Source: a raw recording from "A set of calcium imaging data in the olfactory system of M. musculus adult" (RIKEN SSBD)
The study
The authors use two-photon GCaMP imaging in living adult mice to compare activity during nasal airflow and during odors at several dilutions, in sensory neurons, their glomerular axon terminals and mitral/tufted cells.

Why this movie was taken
It is one recording of many, from a series of narrow strips scanned at about 28 Hz to follow single sniff cycles. A tracheotomized mouse receives artificial sniffing (one cycle per 0.6 s, inferred) and benzaldehyde 1:100 (inferred) for 12 s. GCaMP3 reports calcium in mitral/tufted cells, probably dendrites in glomeruli (inferred). Both panels show the same 441 x 24 µm strip, 0.66 µm per pixel. Top: fluorescence, fixed contrast. Bottom: dF/F against the 48-53 s mean; black no change, red +30%, yellow +80%, white +150% or more, blue -25%, cyan -50%. The 274 frames, 0.102 s apart, each average 3 scans and cover 48.0 to 75.8 s of 81 s. Stimulus and sniff times are not recorded; odor onset at about 55 s (so offset near 67 s) is inferred from sampled trials. No motion or bleaching correction; slow drift or movement can appear as dF/F.

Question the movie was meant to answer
Does fluorescence along the strip change around the odor period, where, in which direction, and does it vary with the sniff cycle?

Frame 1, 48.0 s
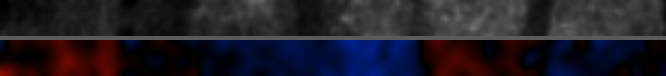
The strip most likely crosses several glomeruli of the olfactory bulb, where the apical dendritic tufts of mitral and tufted cells receive glutamate from sensory axons. Each glomerulus collects axons from neurons expressing one odorant receptor, so its tuft calcium, reported by GCaMP3, reflects that receptor's input after shaping by local inhibitory interneurons. The mottled fluorescent patches, roughly 50 to 80 µm wide, fit glomerular neuropil; the dark gaps are probably unlabelled periglomerular cells or vessels.

Known from other work, airflow alone can drive some sensory neurons, partly through their mechanical sensitivity, so mitral/tufted cells can follow the sniff rhythm without odor. The experiment asks how benzaldehyde changes that activity: it may excite glomeruli whose receptors bind it, while lateral inhibition suppresses others.

Now the bulb should be in its pre-odor state, with artificial sniffing presumably running. The tufts are not uniformly at rest: calcium is modestly above its baseline mean at one end of the strip and in one bright glomerulus farther along, but below it in the neighbouring glomerulus, with a switch at the gap between them. That boundary suggests separate glomerular activity, perhaps different sniff phases, though one frame cannot show rhythm, and small movement or noise could contribute.

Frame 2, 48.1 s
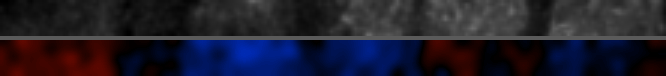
Calcium in the tufts of one dim glomerulus, in the middle-left part of the strip, is falling. It was slightly below its baseline mean 0.1 s ago and is now clearly below it, by about 12%. The drop spans most of that glomerular patch and fades at its dark borders, as expected if its mitral/tufted cells share one receptor's input. The brighter glomerulus beside it stays low, while the far end of the strip and the next bright glomerulus stay modestly raised, the latter more patchily.

A likely cause is a lull in airflow-driven input between sniffs: glutamate release falls, dendritic calcium is cleared and GCaMP3 dims, perhaps helped by periglomerular inhibition. The unequal changes argue against a uniform brightness shift, and the neuropil does not move sideways, though noise in dim tissue could still contribute. A single step shows no rhythm; recurrence about every 0.6 s would support sniff coupling.

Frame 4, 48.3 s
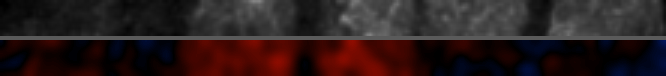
Two neighbouring glomeruli swing from below to above their baseline calcium within about 0.2 s, probably as the next airflow pulse drives their sensory axons to release glutamate onto mitral/tufted tufts. The bright glomerulus recovers first, starting mainly along its edge facing the dim one. The dim glomerulus is still low at that point, then rises almost as a whole within a single 0.1 s step, to about 11% above baseline. The gap between them stays near baseline.

That stagger suggests each glomerulus has its own latency, set by its receptor input and local inhibition. Meanwhile calcium at the far dim end decays toward baseline, and the other bright glomeruli stay near it, so the strip is not simply brightening together. The glomerular borders hold their positions, which makes movement a weaker explanation, though the edge-first rise could include a small shift. This fall and rebound fits sniff-locked drive before odor, but repeated cycles are still needed.

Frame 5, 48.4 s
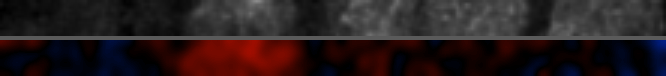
The two neighbouring glomeruli now part ways. Tuft calcium in the dim one keeps climbing, to roughly 14% above baseline across nearly its whole width. In the brighter one, which recovered first, the signal falls back to a patchy near-baseline level in a single 0.1 s step. Separate timing would fit two receptor inputs with different latencies, the earlier tuft perhaps also cut short by periglomerular inhibition.

The fall is fast but not too fast for the indicator. At body temperature GCaMP3 releases calcium at about 5 per second (PMC4630588), a time constant near 0.2 s, so a good part of a calcium-dependent signal can vanish in 0.1 s. The baseline is also a mean over airflow-driven activity, so returning to it need not mean returning to rest. The neuropil keeps its position to within a fraction of a micrometre, which argues against sideways movement, though an axial shift is harder to exclude. Both glomeruli remain candidates for sniff-driven activity, still without odor.

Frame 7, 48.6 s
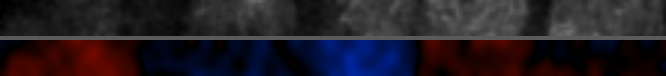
The mitral/tufted tufts have returned to nearly the pattern they showed at 48.0 s, about one inferred sniff cycle (0.6 s) earlier. This is the first hint that their calcium follows airflow before odor. The dim glomerulus loses its roughly 14% rise over 0.2 s and ends slightly below baseline. Its brighter neighbour falls in parallel to about 10% below. As they fall, the far dim end climbs above its mean, patchily and then across most of its width, and the next bright glomerulus rises modestly, keeping a sharp boundary with its low neighbour.

Such opposite phases could arise if receptor inputs peak at different points in the sniff, with periglomerular inhibition perhaps deepening the troughs. Recurrence makes random noise less likely. Tissue movement locked to the sniff would recur too, but the neuropil does not shift measurably sideways between these frames, and a depth change would have to brighten some glomeruli while dimming their neighbours. More cycles can test the rhythm.

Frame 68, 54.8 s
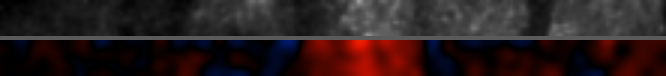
The mitral/tufted tufts have followed a steady 0.60 s rhythm for about ten cycles, very probably airflow, since this is still just before the estimated odor onset. Calcium in the two central glomeruli swings about 12% either side of its mean in each cycle. In the latest one, the brighter of them is high at 54.2-54.3 s, sinks over about 0.3 s to about 8% below baseline, then climbs within 0.2 s to about 18% above. The dim neighbour repeats this roughly 0.1 s later: it peaks at 54.3-54.4 s, bottoms out at 54.7 s and is only now back near baseline. The far dim end and the other bright glomerulus follow the same period with swings of only 2-3%, peaking about 0.2 s before the central pair, so the strip is not pulsing as one.

A fast rise and slower decay fit a burst of axonal glutamate followed by calcium clearance and GCaMP3 unbinding. Movement is unlikely to explain it: the neuropil brightens in place, shifting by no more than about 0.1 µm between sniff phases, and a shared shift would not produce these lags. They probably reflect different receptor inputs or local inhibition. The latest peak matches earlier ones, so it shows no odor response.

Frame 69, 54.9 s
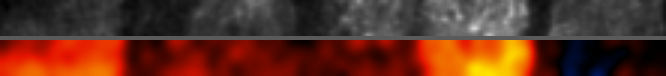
Benzaldehyde has very probably reached the nose, and the bulb begins a selective odor response. Within one 0.1 s step, the mitral/tufted tufts at the far dim end rise from near baseline to roughly 35% above it. Those of the bright glomerulus beyond the middle one rise to about 55%, and more in patches. Both far exceed any earlier sniff-related rise there and stop at sharp borders. The neuropil also brightens in place, so movement is an unlikely main cause.

The two glomeruli lie about 200 µm apart, with weakly responding ones between them. This fits separate receptors that both bind benzaldehyde, releasing glutamate onto their tufts together, rather than activity spreading through tissue. Meanwhile the central pair stays on its airflow schedule: the middle bright glomerulus eases from about 18% to 12% above baseline, while its dim neighbour climbs to about 13%, both within their pre-odor range. If this is odor, the response should persist or recur with each sniff.

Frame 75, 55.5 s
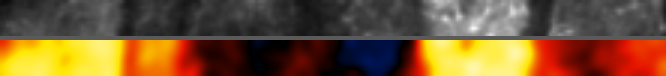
Benzaldehyde now drives most glomeruli in the strip, each with its own time course, within about one inferred sniff. Calcium in the strongly driven bright glomerulus reaches at least 150% above baseline by 55.1 s. It is still roughly 100% up at 55.5 s, while the far dim end holds at 80-100%. Continued axonal glutamate release and slow GCaMP3 decay could both sustain this.

The glomeruli between them respond only briefly, so "weakly responding" in my last note was premature. The larger one reaches about 60% at 55.1 s, then returns to baseline by 55.5 s, and its neighbour dips below baseline. Local inhibition may cut them short, but the dip resembles pre-odor troughs and is not yet odor suppression.

Two others fire late. The tufts of a narrow dim glomerulus beside the far dim end jump at 55.3 s, just as the larger transient one declines, and those at the opposite end climb over 55.1-55.4 s. Lower-affinity receptors or release from inhibition could explain such delays. These opposing, sharply bordered changes argue against movement or spreading activity.

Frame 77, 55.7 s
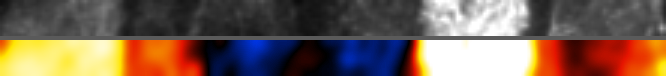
The two strongly driven glomeruli get a second push, probably from the next benzaldehyde-laden sniff, as the response now recurs as well as persists. The bright glomerulus climbs from about 100% to at least 150% above baseline over 0.1-0.2 s, roughly 0.5-0.6 s after its first peak. The far dim end rises more gradually to perhaps 110-115%.

The two glomeruli between them sink together over 0.2 s, in places to about 15% below baseline. That is no deeper than pre-odor troughs, but the dim one's airflow rhythm put its next peak near 55.6 s, and it falls straight through that time with no upswing. This favours odor-evoked suppression more than in my last note. Interneurons recruited by the active glomeruli could cause it, as could a loss of axonal glutamate; in anaesthetized and awake mice, suppressed mitral/tufted calcium usually accompanies reduced glutamate input (PMC8059884). A shifted phase could still look the same.

The narrow late glomerulus fades slightly and the opposite end changes little, so the second push is selective.

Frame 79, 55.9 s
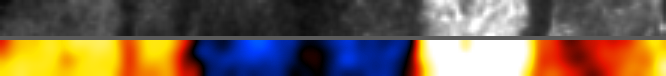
The late-firing glomeruli now get their own second push, so calling it selective in my last note was premature: they follow the same sniffs with a longer delay. The narrow glomerulus beside the far dim end holds nearly steady at first, then jumps to roughly 70% above baseline in one 0.1 s step, about 0.6 s after its first jump. The opposite end also climbs, to above 50% in its outer part. Meanwhile the far dim end slips from its peak to perhaps 80%, so neighbouring tufts move in opposite directions, as expected if each receptor input has its own phase in the sniff.

The two central glomeruli keep sinking, to about 14% below baseline on average and 20-25% in patches, beyond the pre-odor troughs I described. The larger one's brief excitation of the previous sniff has not recurred on schedule. This strengthens the case for odor suppression. Interneurons could be removing the airflow-driven activity, or the sensory axons may be delivering less glutamate; calcium in the tufts alone cannot separate these.

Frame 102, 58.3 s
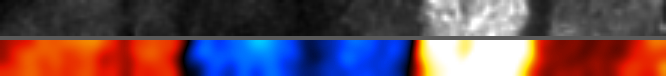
The odor response settles into a sustained state with strong suppression. The two central glomeruli sink smoothly, with a time constant of roughly 0.4-0.5 s, and their tuft calcium now holds at about 30% below baseline in the dim one and 24% in its neighbour, with a sniff rhythm of well under 1% left of the earlier 12%. This makes the shifted phase I allowed at 55.7 s unlikely: airflow-driven activity has stopped and calcium has simply been cleared. Interneurons driven by the active glomeruli could silence it, but loss of axonal glutamate is at least as likely, since suppressed mitral/tufted calcium elsewhere nearly always accompanies suppressed glutamate (PMC8059884).

Excitation peaks over the first two or three sniffs and then weakens unevenly. The far dim end, once above 100%, now cycles at roughly 25-60%, the narrow glomerulus peaks near 70% after reaching 97%, and the outer part of the opposite end falls from about 57% to 30%. The narrow glomerulus is still highest when its neighbour, the far dim end, is lowest, so their opposite phases persist. The bright glomerulus dips to about 105% and then climbs to at least 150%, where the display limit could hide a smaller peak.

Receptor adaptation, depleted axon terminals or presynaptic inhibition could explain this fading. Its selectivity argues against bleaching.

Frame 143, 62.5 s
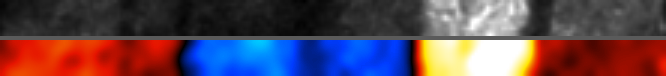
Excitation levels off during the presumed odor period, while suppression holds steady. At its peak in the sniff cycle, calcium in the far dim end fell from about 57% to 38% above baseline by 60 s and has stayed near there since. The narrow glomerulus still declines, peaking now near 50%. The opposite end's outer part drops from about 30% to below 20%, while its inner part pulses more clearly, up to about 20%. The bright glomerulus swings from roughly 90% to 140%, and one side no longer reaches the display limit, so its peak has weakened at least there.

Sniff-locked drive survives this decline: the narrow glomerulus still peaks as the far dim end bottoms out. Adaptation or presynaptic inhibition therefore probably reduces the gain of each input without breaking its timing.

The two central glomeruli remain about 33% and 25% below baseline, almost without rhythm. Background light that is not subtracted makes these falls look smaller than they are, most of all in dim tissue: the dim glomerulus is now about as dark as the gaps were before odor. Its calcium may therefore be near GCaMP3's floor, hiding any partial relief. Recovery after odor offset would help exclude bleaching or drift.

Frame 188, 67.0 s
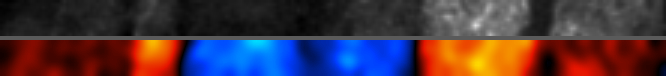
The odor drive probably begins to end here, close to the inferred odor offset, although the last sniffs were still effective. Since 62.5 s the far dim end's peaks had slowly grown, from about 40% to 50% above baseline, and the opposite end's inner part pulsed up to 25-34% nearly in time with the bright glomerulus, which still reached about 140%. Excitation had therefore slightly recovered, so adaptation was not simply continuing.

The next push then fails to arrive on time. Over 0.4 s the bright glomerulus falls steadily to about 55% and the far dim end to about 11%, both below their values one sniff earlier and below their recent troughs. Less axonal glutamate with calcium clearance and GCaMP3 unbinding would give such a decay, but one late or weak sniff could too.

The narrow glomerulus still peaks near 50%, as its longer delay predicts. The central pair stays about 25-32% below baseline, so suppression has not yet lifted.

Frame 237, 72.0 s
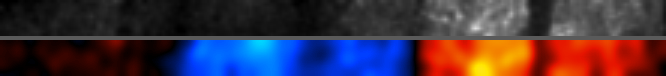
The odor drive has largely ended, but the bulb has not returned to its pre-odor state. The bright glomerulus and far dim end collapsed within about 0.5 s, the latter dipping to about 10% below baseline before settling near it. The narrow glomerulus kept pulsing at about 20%, then faded to baseline by roughly 70.5 s. This supports true odor offset near 67 s, rather than the single late or weak sniff I allowed.

The bright glomerulus then resumed a strong sniff rhythm, swinging between about 20-25% and 50-60% above baseline, although airflow barely moved it before odor. Residual benzaldehyde acting on its most sensitive receptors could explain this, as could a lasting excitability change.

The inner part of the opposite end does something different: after falling to about 8% at 67.5 s, it climbs over several seconds to 30-40%, above any level it reached during odor, and peaks as the bright glomerulus bottoms out. This delayed rise resembles a rebound or off response; a few percent of glomerular regions respond to odor offset in other work (PMC3578271).

The central pair remains about 33% and 25% below baseline, almost without rhythm. Persistent inhibition, or sensory axons left less responsive to airflow, would fit. The slow rise and the lasting suppression also follow odor in three other trials of this strip, so focal drift is unlikely to be the main cause.

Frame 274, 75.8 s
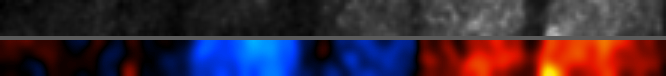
The bulb is only partly recovering about 9 s after the inferred odor offset. The bright glomerulus still follows the sniff, but more weakly: its peaks decline from about 55% to 40% above baseline and its troughs to about 15%. Fading residual benzaldehyde, or excitability returning to normal, would fit. The far dim end and narrow glomerulus stay near baseline.

The central pair begins to wake. The brighter one rises from about 23% to 12-20% below baseline and regains a 0.6 s rhythm from about 73.5 s, swinging 3% either side and peaking about 0.2 s after the bright glomerulus, as before odor. Airflow is therefore driving it again in its old phase. Its dim neighbour lags behind, still about 30% below, with only a first faint pulse near 75.4 s. Unequal relief fits inhibition or unresponsive axons recovering at each glomerulus's own pace. The brighter glomerulus recovers similarly in two of three other trials of this strip.

The opposite end's inner part stays about 30-40% up with little clear rhythm. The tissue jumped sideways by 2-3 µm near 72.7 s, so the hot spot of about 80% at its border is probably partly movement. That single jump cannot create the returning rhythm.

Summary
Mitral/tufted tufts in each glomerulus receive glutamate from sensory axons sharing one odorant receptor, while local interneurons shape their output. Before odor (48-54.8 s), the two central glomeruli carried a steady 0.60 s calcium rhythm of about 12% either side of the mean, probably airflow-driven, the dim one lagging its neighbour by about 0.1 s. The others barely followed airflow.

From 54.9 s, presumed benzaldehyde excited the far dim end and the bright glomerulus. The narrow glomerulus and opposite end followed by about 55.3 s. The central pair fired once (about 53% and 34%), then sank smoothly to 30% and 24% below baseline by 58.3 s and lost nearly all rhythm. Excitation peaked over the first few sniffs, weakened until about 60 s in the far dim end and longer in the narrow glomerulus, and stayed pulsed. The bright glomerulus still peaked near 140%.

Around 67 s the drive collapsed, with weakening pulses in the narrow glomerulus until about 70.5 s. The bright glomerulus kept a new, slowly fading sniff rhythm, and the opposite end rose to 30-40% after the odor. From about 73.5 s the brighter central glomerulus regained a weak rhythm in its old phase; its dim neighbour had barely begun.

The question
Fluorescence along the strip clearly changes around the inferred odor period, in both directions: excitation in the outer glomeruli and the bright glomerulus, suppression in the central pair after one brief excitation. The step near 55 s, the collapse near 67 s and the lasting after-effects recur in three other trials of the strip, though the brighter central glomerulus is less suppressed in one of them.

Fluorescence does vary with the sniff cycle. The same 0.60 s period appears before, during and after odor, with stable lags between glomeruli and no matching tissue movement. Sniff times were not recorded, however, so only relative phase is known, not position within inhalation or exhalation. The display limit hides the bright glomerulus's first peaks, unsubtracted background understates changes in dim tissue, and a 2-3 µm jump near 72.7 s affects local late values.

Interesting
1. The glomeruli most rhythmic in airflow became the suppressed ones, whereas the narrow and bright glomeruli, almost without rhythm before odor, became strongly pulsed. The same pairing holds in three other trials, but only a few glomeruli are seen and the mechanism is open. Interneurons could silence the airflow input, or the axons could release less glutamate, as usually accompanies such suppression elsewhere (PMC8059884). Imaging glutamate or axon terminals alongside tufts, with GABA receptors blocked, would separate them.

2. Neighbouring glomeruli peak at different points in the cycle: the narrow one stays about 0.3 s behind the bright one as responses weaken, and the recovering central glomerulus returns to its pre-odor phase. Timing could therefore carry identity while gain adapts. Confidence is moderate: 0.1 s frames and slow GCaMP3 limit precision. Recorded airflow, a faster indicator and several dilutions would test it.

3. Suppression outlasts the odor by at least 9 s, while calcium at the opposite end rises only after it. Lasting inhibition, unresponsive axons, an off response or residual odor could explain this. Recurrence across trials makes chance focal drift unlikely, but odor-linked tissue changes remain possible. A photoionization detector, a calcium-insensitive reference dye and blank-air controls would help.

